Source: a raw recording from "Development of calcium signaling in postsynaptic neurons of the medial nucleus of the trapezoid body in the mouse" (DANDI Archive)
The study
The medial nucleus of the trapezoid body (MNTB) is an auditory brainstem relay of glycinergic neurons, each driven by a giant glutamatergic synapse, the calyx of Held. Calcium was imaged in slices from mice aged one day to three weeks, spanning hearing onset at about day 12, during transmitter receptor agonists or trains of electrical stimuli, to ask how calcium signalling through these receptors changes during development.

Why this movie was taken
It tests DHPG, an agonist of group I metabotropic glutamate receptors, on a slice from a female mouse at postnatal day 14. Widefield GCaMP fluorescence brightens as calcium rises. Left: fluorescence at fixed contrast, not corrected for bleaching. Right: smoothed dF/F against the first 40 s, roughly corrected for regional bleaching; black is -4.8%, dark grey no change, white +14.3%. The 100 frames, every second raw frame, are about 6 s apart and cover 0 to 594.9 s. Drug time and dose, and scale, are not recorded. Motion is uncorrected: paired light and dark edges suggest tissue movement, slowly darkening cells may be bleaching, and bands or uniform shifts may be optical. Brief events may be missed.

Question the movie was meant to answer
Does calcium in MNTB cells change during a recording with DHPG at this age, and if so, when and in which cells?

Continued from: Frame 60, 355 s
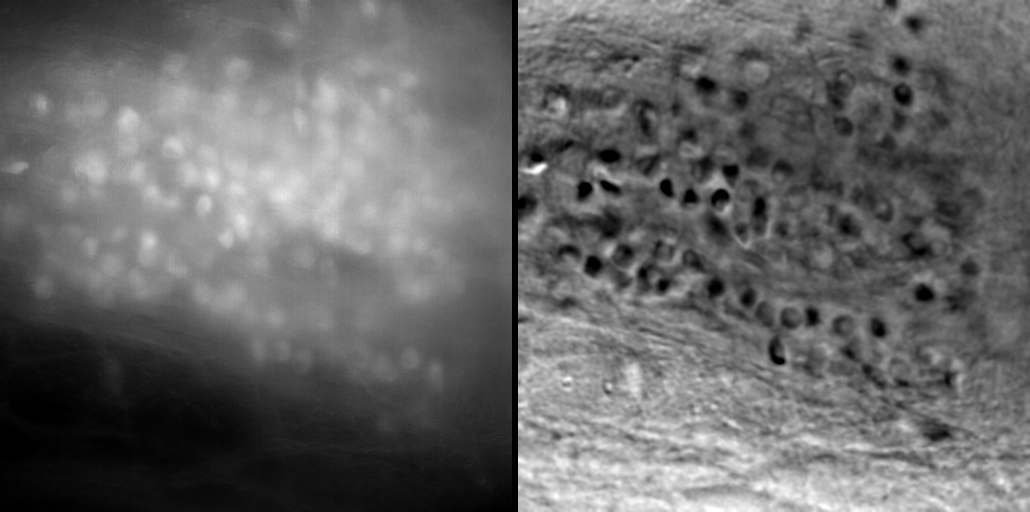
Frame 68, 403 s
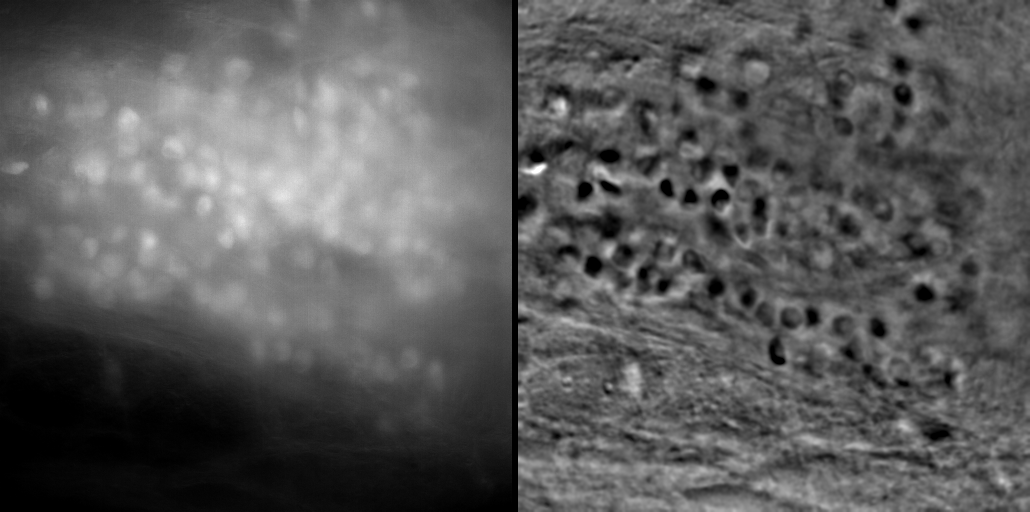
The MNTB neurons show no calcium rise from 355 to 403 s, but the diffuse brightening that began at about 144 s now fades. After about 361 s the cell-poor side loses roughly 5 percentage points of dF/F by 403 s and mid-nucleus about 1 point. In raw fluorescence, after allowing for bleaching, the fall is similar in bright and dim tissue, mirroring the rise. Calcium clearing from labelled cells should remove most light where labelling is densest; loss of added light from a washing-out solution or changed optics fits better. The jolt at 343 s shortly before could belong to a solution change, but that is a guess.

The somata do not follow this fall with one of their own. They lose contrast against their surroundings at about the earlier rate, and the crescents and dark patches deepen slowly as the slice keeps drifting. A large, sustained store release should have been visible; a weak or brief response could still be missed.

The elongated cell keeps its outline, and its excess grows slightly, to nearly 7%, as its surroundings fade. With no recovery, sustained calcium elevation cannot be told from a lasting shift in position or focus.

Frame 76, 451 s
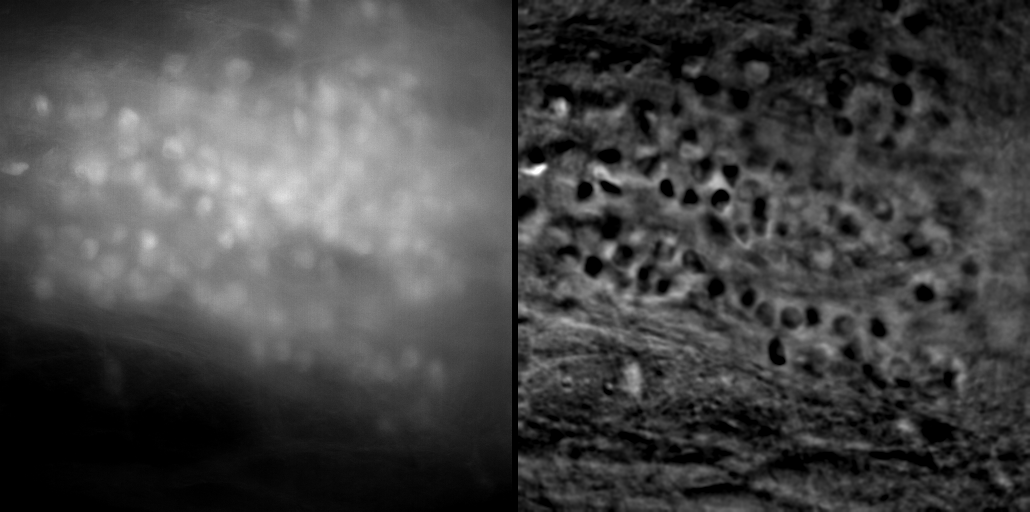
The MNTB neurons show no calcium rise between 403 and 451 s. The diffuse fade finishes at about 421 s, close to the bleaching-corrected baseline, and no soma rises or falls with it beyond its surroundings. The slice still drifts slowly, so dark patches and rims deepen a little while keeping their outlines. A large, lasting store release through group I mGluRs is therefore not evident in the visible cells; a small or brief one could still be missed.

The tissue flanking the nucleus darkens modestly at 427 s, recovers by 433 s, then darkens sharply on both sides between 445 and 451 s. Somata lying within the far flank darken with their surroundings, while those in mid-nucleus barely change. A shared fall in calcium is unlikely, because these abrupt changes also cover nearly unlabelled tissue, where slight dimming of background light weighs most in dF/F.

The elongated cell in the cell-poor tissue keeps its outline, and its excess over the surroundings creeps up from nearly 7% to about 7.5%. It does not decay as the diffuse signal clears, which is unlike a response that recovers with washout.

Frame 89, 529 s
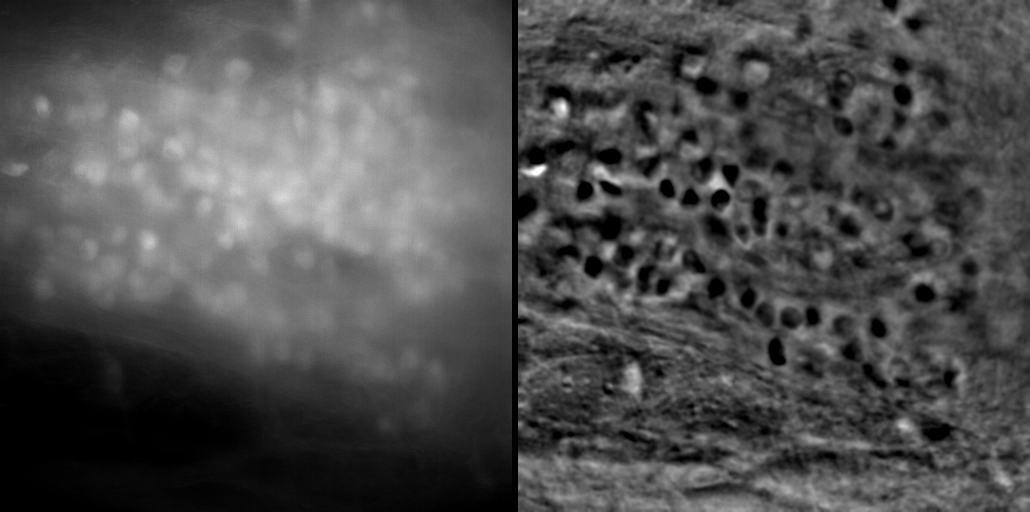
The MNTB neurons show no calcium rise between 451 and 529 s. Dark somata, rims and crescents keep their outlines while the slice goes on drifting slowly, and no cell body fills in with signal. Raw GCaMP fluorescence across the nucleus also continues to dim slightly, so the bleaching correction is unlikely to be hiding a large shared rise. A small rise offset by bleaching could still escape notice.

The flanking tissue recovers from its darkening by 457 s and stays nearly level until it darkens once more at 523 s, recovering by 529 s. Somata within the far flank lighten with it, which supports a shared background change rather than a calcium fall and recovery. The darkest somata do not recover, so their loss belongs to the cells or their position. It has accumulated steadily since the first minute, with no break when the diffuse brightening came or went, so bleaching and lost focus are likelier than a drug-driven fall in resting calcium.

The elongated cell remains pale, levelling off at about 8% above its surroundings. Without a decay, its signal looks more like lasting displacement or focus change than a transient mGluR response, but sustained calcium elevation remains possible.

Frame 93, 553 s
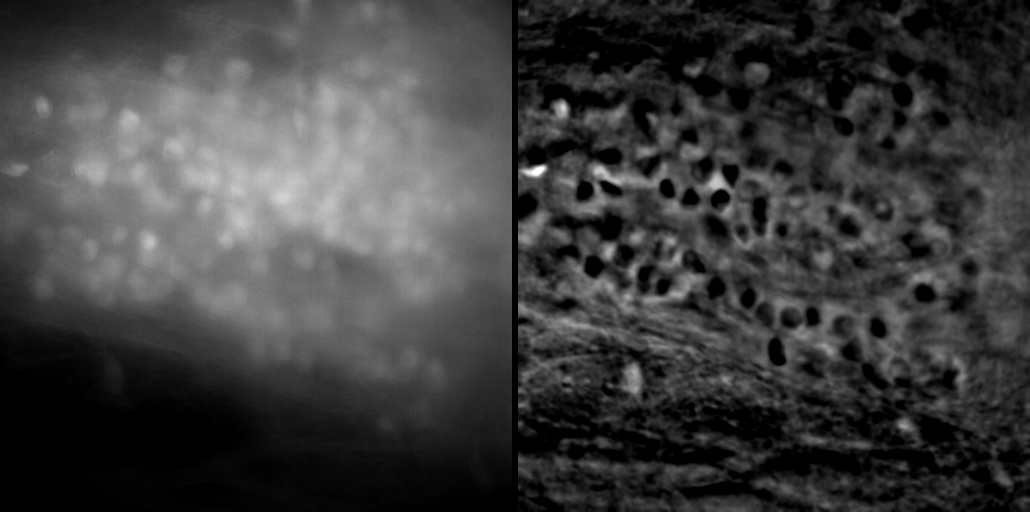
The MNTB neurons show no calcium rise between 529 and 553 s. Their dark patches, rims and crescents keep the same outlines, and no soma fills in evenly as mGluR-driven store release should make it do.

The tissue flanking the nucleus darkens on both sides, mostly within the first 12 s, and stays dark to 553 s; somata within the far flank darken with it. Mid-nucleus dims only slightly. Calcium clearance can occur on such a time scale, but no preceding rise is visible here, and the change has the banded, nucleus-sparing distribution of the earlier abrupt reversals. A lasting drop in background light therefore remains likelier than a shared calcium fall. It also differs from the slow fade after 361 s, which took about a minute and included the nucleus.

The elongated cell in the cell-poor tissue stays pale while its surroundings darken, so its signal is local. A small pale spot farther along that tissue also persists, but a dark patch lies directly beside it, which suggests displaced structure rather than an active cell. Neither shows a new rise, and a weak response to DHPG still cannot be excluded.

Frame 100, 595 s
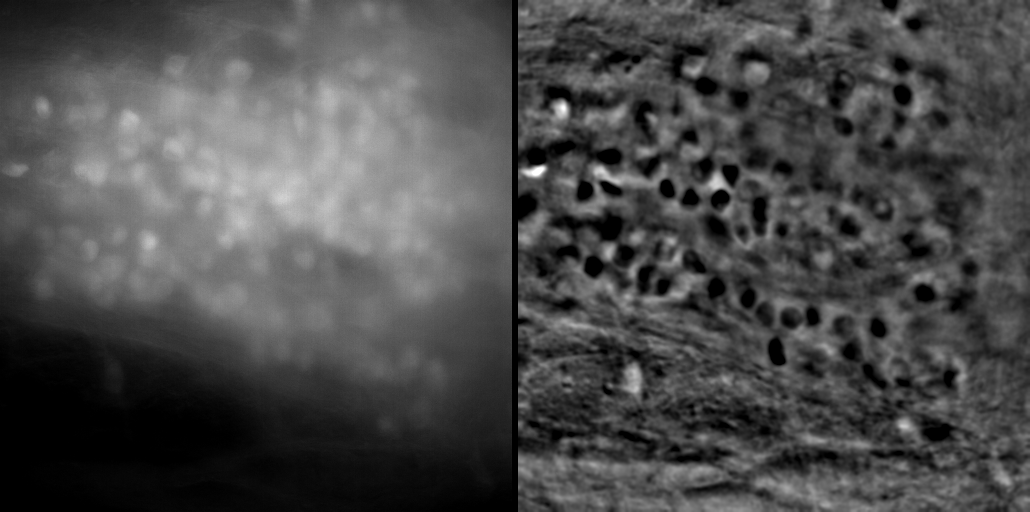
The MNTB neurons end the recording without a calcium rise that can be separated from movement or background. Dark somata, rims and crescents hold their outlines from 553 to 595 s, and no cell body fills in with signal. The flanking tissue recovers by 559 s, darkens at 565 s, and is pale again by 577 s, then stays nearly level. Reversals within about 6 s, shared with almost unlabelled tissue, make the slow calcium clearance I considered at 553 s less likely still.

The elongated cell in the cell-poor tissue stays pale to the end, about 8% above its surroundings. Its brightening began in the first minute and never recovers, so it does not follow the diffuse rise between about 144 and 421 s; focus or position is the likelier cause.

That diffuse rise offers a plausible time for DHPG in the bath, and no soma adds a calcium rise of its own during it. In another P14 DHPG recording from this dataset, two large neurons do rise by 3-4% over their surroundings and recover, so a response of that size can be seen with this method. Weak coupling of group I mGluRs to calcium stores after hearing onset could explain the quiet neurons here, but so could ineffective drug delivery or poorly responsive cells.

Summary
MNTB principal neurons normally fire to the calyx of Held through fast glutamate receptors. DHPG tests a slower route, which in other neurons runs from mGluR1/5 through IP3 to calcium store release. The neurons rested at 0 s and showed no calcium rise of their own by 595 s. The main timed event is diffuse: the whole field brightens from about 144 s, plateaus from 174 s to the mid-340s, and fades between about 361 and 421 s. It adds 2-3% in the nucleus and up to 9% in the dim tissue beside it, but the added light is similar in both, so it does not follow GCaMP labelling as a neuronal calcium rise should. Meanwhile most somata dim steadily against their surroundings, by a median of 3.4% at the end, starting in the first minute and without a break at the diffuse rise. Slow drift and loss of focus, with bleaching, probably explain this. The slice jolted at 114 and 343 s, returning almost fully by 349 s after the second. Abrupt darkening and brightening of the flanks is a separate, optical flicker that spares mid-nucleus.

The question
The movie shows a timed fluorescence change, but not a convincing calcium response in MNTB cells. The diffuse rise and fall probably mark the drug period: other DHPG recordings here brighten diffusely from about 130-150 s. Its even distribution suggests added light, perhaps from the solution, rather than calcium. By contrast, NMDA in a recording from the same mouse produced a rise that grew several-fold with labelling. None of 85 tracked profiles rose above its surroundings and recovered with the diffuse signal. Two large neurons in another P14 DHPG recording did so, by 3-4%, so a response of that size should have been detectable here in a cell that stayed in focus. Small, brief or out-of-focus responses could be missed. Since drug time and dose are unknown and these cells have no positive control within the run, the movie cannot establish that P14 neurons lack a DHPG response.

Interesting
The diffuse rise is clear, its source uncertain. Fluorescence of the drug solution is a guess; blurred calcium signal from glia is another, since olfactory bulb astrocytes still respond to DHPG at P11-P14, though less than half as strongly as at P7-P10 (PMC13522448). DHPG over an unlabelled slice, and over a labelled slice with mGluR1 and mGluR5 blocked, would separate these.

Principal neurons lose signal unequally: neighbouring profiles range from a 12% loss to a 6% gain over their surroundings. The gain in one soma comes as its outline sharpens while neighbours blur, so focal drift is likeliest, but differences in resting calcium or cell health would matter. Z-stacks with a calcium-insensitive reference dye and a vehicle control would test this.

The elongated cell beside the nucleus may be a glial cell or scattered neuron. It becomes paler from the first minute, pauses while the slice is still, grows again as drift resumes and never recovers, which favours focus over calcium. Astrocyte and neuronal markers would identify it; refocusing and timed DHPG washout would test for a real response.

